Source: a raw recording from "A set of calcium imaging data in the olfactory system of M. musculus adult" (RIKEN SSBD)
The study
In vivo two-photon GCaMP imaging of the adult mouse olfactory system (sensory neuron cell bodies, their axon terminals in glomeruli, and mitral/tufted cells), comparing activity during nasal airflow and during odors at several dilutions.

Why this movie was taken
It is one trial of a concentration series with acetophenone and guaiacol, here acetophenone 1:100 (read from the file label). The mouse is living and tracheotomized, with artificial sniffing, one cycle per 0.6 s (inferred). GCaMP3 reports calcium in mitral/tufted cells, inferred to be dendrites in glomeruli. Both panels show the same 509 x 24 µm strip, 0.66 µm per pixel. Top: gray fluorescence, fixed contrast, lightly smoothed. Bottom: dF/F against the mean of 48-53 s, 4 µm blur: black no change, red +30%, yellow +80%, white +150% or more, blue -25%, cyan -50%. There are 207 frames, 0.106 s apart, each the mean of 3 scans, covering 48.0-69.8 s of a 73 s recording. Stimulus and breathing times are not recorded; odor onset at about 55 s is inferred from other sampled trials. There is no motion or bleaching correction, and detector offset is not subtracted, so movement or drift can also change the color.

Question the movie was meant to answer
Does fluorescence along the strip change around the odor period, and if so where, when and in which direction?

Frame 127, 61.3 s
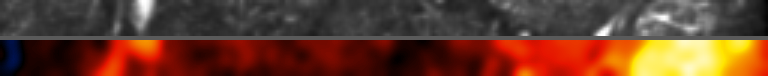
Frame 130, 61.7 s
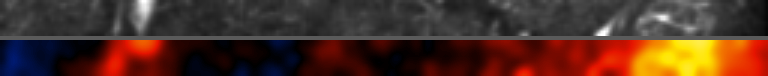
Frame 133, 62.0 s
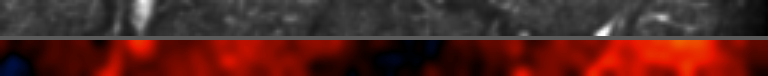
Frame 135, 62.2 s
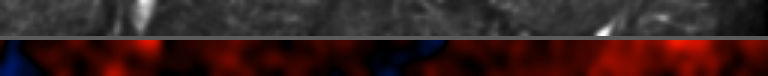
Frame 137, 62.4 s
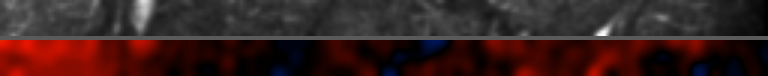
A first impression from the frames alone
Suppression lifts while the strongest glomerulus is still highly excited. Seen: the far neuropil, low and without pulses through 61.0 s, is back near baseline by 61.2-61.3 s, and the neuropil between upright process and core reaches about +11%. Dendrites beyond the oblique process are then still near +95 to +110%, and they still rise with that sniff before collapsing from about 61.6 s. Inference: if lateral inhibition driven by this strongest glomerulus caused the suppression, it should persist while that glomerulus fires. Release within one sniff at odor offset fits loss and return of the territory's own airflow-driven sensory input better. Inhibition from glomeruli outside the strip, or slow GCaMP3 decay hiding an earlier drop in firing, could also explain it.

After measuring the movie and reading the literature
Silenced patch restarts while strong neighbour stays active
In one mouse's smell centre, a patch that loses its breath-by-breath activity during an odor regains it within one sniff when the odor ends in all five trials, and in the two guaiacol trials the most strongly excited neighbour on the strip was still active at that moment, so that neighbour alone does not explain the silence there.

No sensory input or inhibition was measured here, and the comparison on which the reader's argument rests fails in its own movie. In acetophenone 1:100 the strongest dendrites, though still +178% bright at 61.33 s, were living partly on slow calcium decay: their sniff rise fell from 0.62 to 0.24 and their deconvolved drive to about half in the very sniff that released the far region (0.43-0.62 over three decay constants). At 1:300 and 1:2700 they lost still more. By the reader's own refutation test, drive and suppression ended together in three of three acetophenone trials.

The release itself is real. Before odor the far region flickers with each artificial sniff. During odor the flicker nearly vanishes, then returns in one sniff in five of five trials. In the main movie the largest of seven late-odor rises is 0.035, the release rise 0.167 and the baseline median 0.151. Regional shift is at most one pixel, and neither window shifts nor extra averaging removes it. The pocket between upright process and core does not belong with it: it was only halved, recovered gradually here, and in three other trials regained full pulses a sniff later.

The two guaiacol trials test the idea properly. At 1:900 the strongest dendrites run one more sniff at 0.97 of their prior drive while the far flicker returns. At 1:100 they stay excited to the end of the movie; at matched drive, far rises average 0.053 in three odor sniffs and 0.140 in fourteen later ones. So in these two trials that glomerulus alone does not keep the far region silent. Reservations: its drive was at its lowest just before release, and far flicker at 1:100 stayed below baseline (0.136 versus 0.180).

The cause remains open. Core drive falls in the release sniff in five of five trials and mid to under half, so inhibition from those or unseen glomeruli is a serious rival. Against it, one acetophenone trial shows a normal far pulse at peak core drive, with weaker or no pulse in the other two. Loss and return of the region's own input is my preferred inference, at about even odds, mainly because glutamate imaging elsewhere found M/T suppression nearly always paired with reduced glutamate (PMC8059884). Rapid resumption at offset is known in odor-inhibited juxtaglomerular cells (PMC3578271).

What is left as new is a sniff-resolved dissociation in two trials of one strip in one mouse, with inferred odor timing. The presumed source paper could not be read and may already plot it.

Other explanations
1. Inhibition from core, mid or off-strip glomeruli ending in the release sniff: 0.35. For: core drive falls to between -0.11 and 0.26 and mid to 0.31-0.48 of prior values in 5/5 trials. Against: in Acp100 far gives a normal 0.20 rise in the sniff of peak core drive (4.28) and is silent later at 0.5-0.8; Acp300 shows a smaller 0.10, Acp2700 only 0.03, so this evidence is from 1-2 of 3 trials. Far suppression is weaker with guaiacol (-0.05 to -0.06) than acetophenone (-0.14 to -0.15) although core and mid responses in the same window are larger; this compares odors and is only suggestive.

2. Inhibition from last alone: 0.05 as the cause in all trials. For: drive falls together with release in 3/3 acetophenone trials. Against: 2/2 guaiacol trials.

3. Slow calcium decay hiding an earlier fall of last: true in part in Acp100 (drive 0.43-0.62 of prior, depending on tau); not in guaiacol (0.84-1.03).

4. Motion, focus, saturation, averaging: 0.02.

5. Cortical or neuromodulatory feedback: 0.08, untested.

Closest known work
NEAREST: PMC8059884 (opened): dual glutamate and calcium imaging; suppressive M/T calcium responses were nearly always accompanied by reduced glutamate, with little evidence for lateral or feedforward inhibition. It names receptor-level inhibition, OSN adaptation and loss of external-tufted drive. Same: the conclusion, on better evidence (input imaged). Left as new: only the sniff-by-sniff offset comparison with a neighbour that stays active, in 2 trials; I saw none in the passages read.

PMC3578271 (opened): INHIBITED juxtaglomerular neurons rapidly resume firing at odor offset, 4/7 with rebound; a glomerulus with an odor-evoked decrease is shown. Same: ongoing activity, suppression, quick release. Differs: mainly juxtaglomerular cells, not M/T dendrites.

PMC7335155 (opened): antagonism and inhibitory responses in OSNs; a receptor-level mechanism, imaged in OSNs rather than M/T cells.

PMC11908152 (opened): M/T glomerular suppression grows with excitation; modelled by interglomerular inhibition. The opposing view.

PMC13116878 (opened): basal glomerular activity depends partly on airflow.

PMC6367436 (search result only): lateral inhibition is scarce, from a handful of glomeruli.

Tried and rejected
First script failed on a missing module. Whole-left registration rejected because dy hit the search limit; replaced by local high-pass registration with an imposed-shift control. Color-derived percentages replaced by gray-panel values. Near and far as one released territory: rejected. The far burst at about 62.3-62.6 s (+38% in Acp100, similar in Acp300) is later than release and not counted. Fitted decay constants ranged 0.23-1.69 s, so drive was computed at 0.3, 0.45 and 0.7 s. On review I added matched-drive, baseline-range and window-shift tests. They support far release but show that Gua100 far stays below baseline and that two Gua100 near sniffs overlap the odor range. Not possible here: glutamate imaging, GABA block, valve or PID timing, a second mouse.

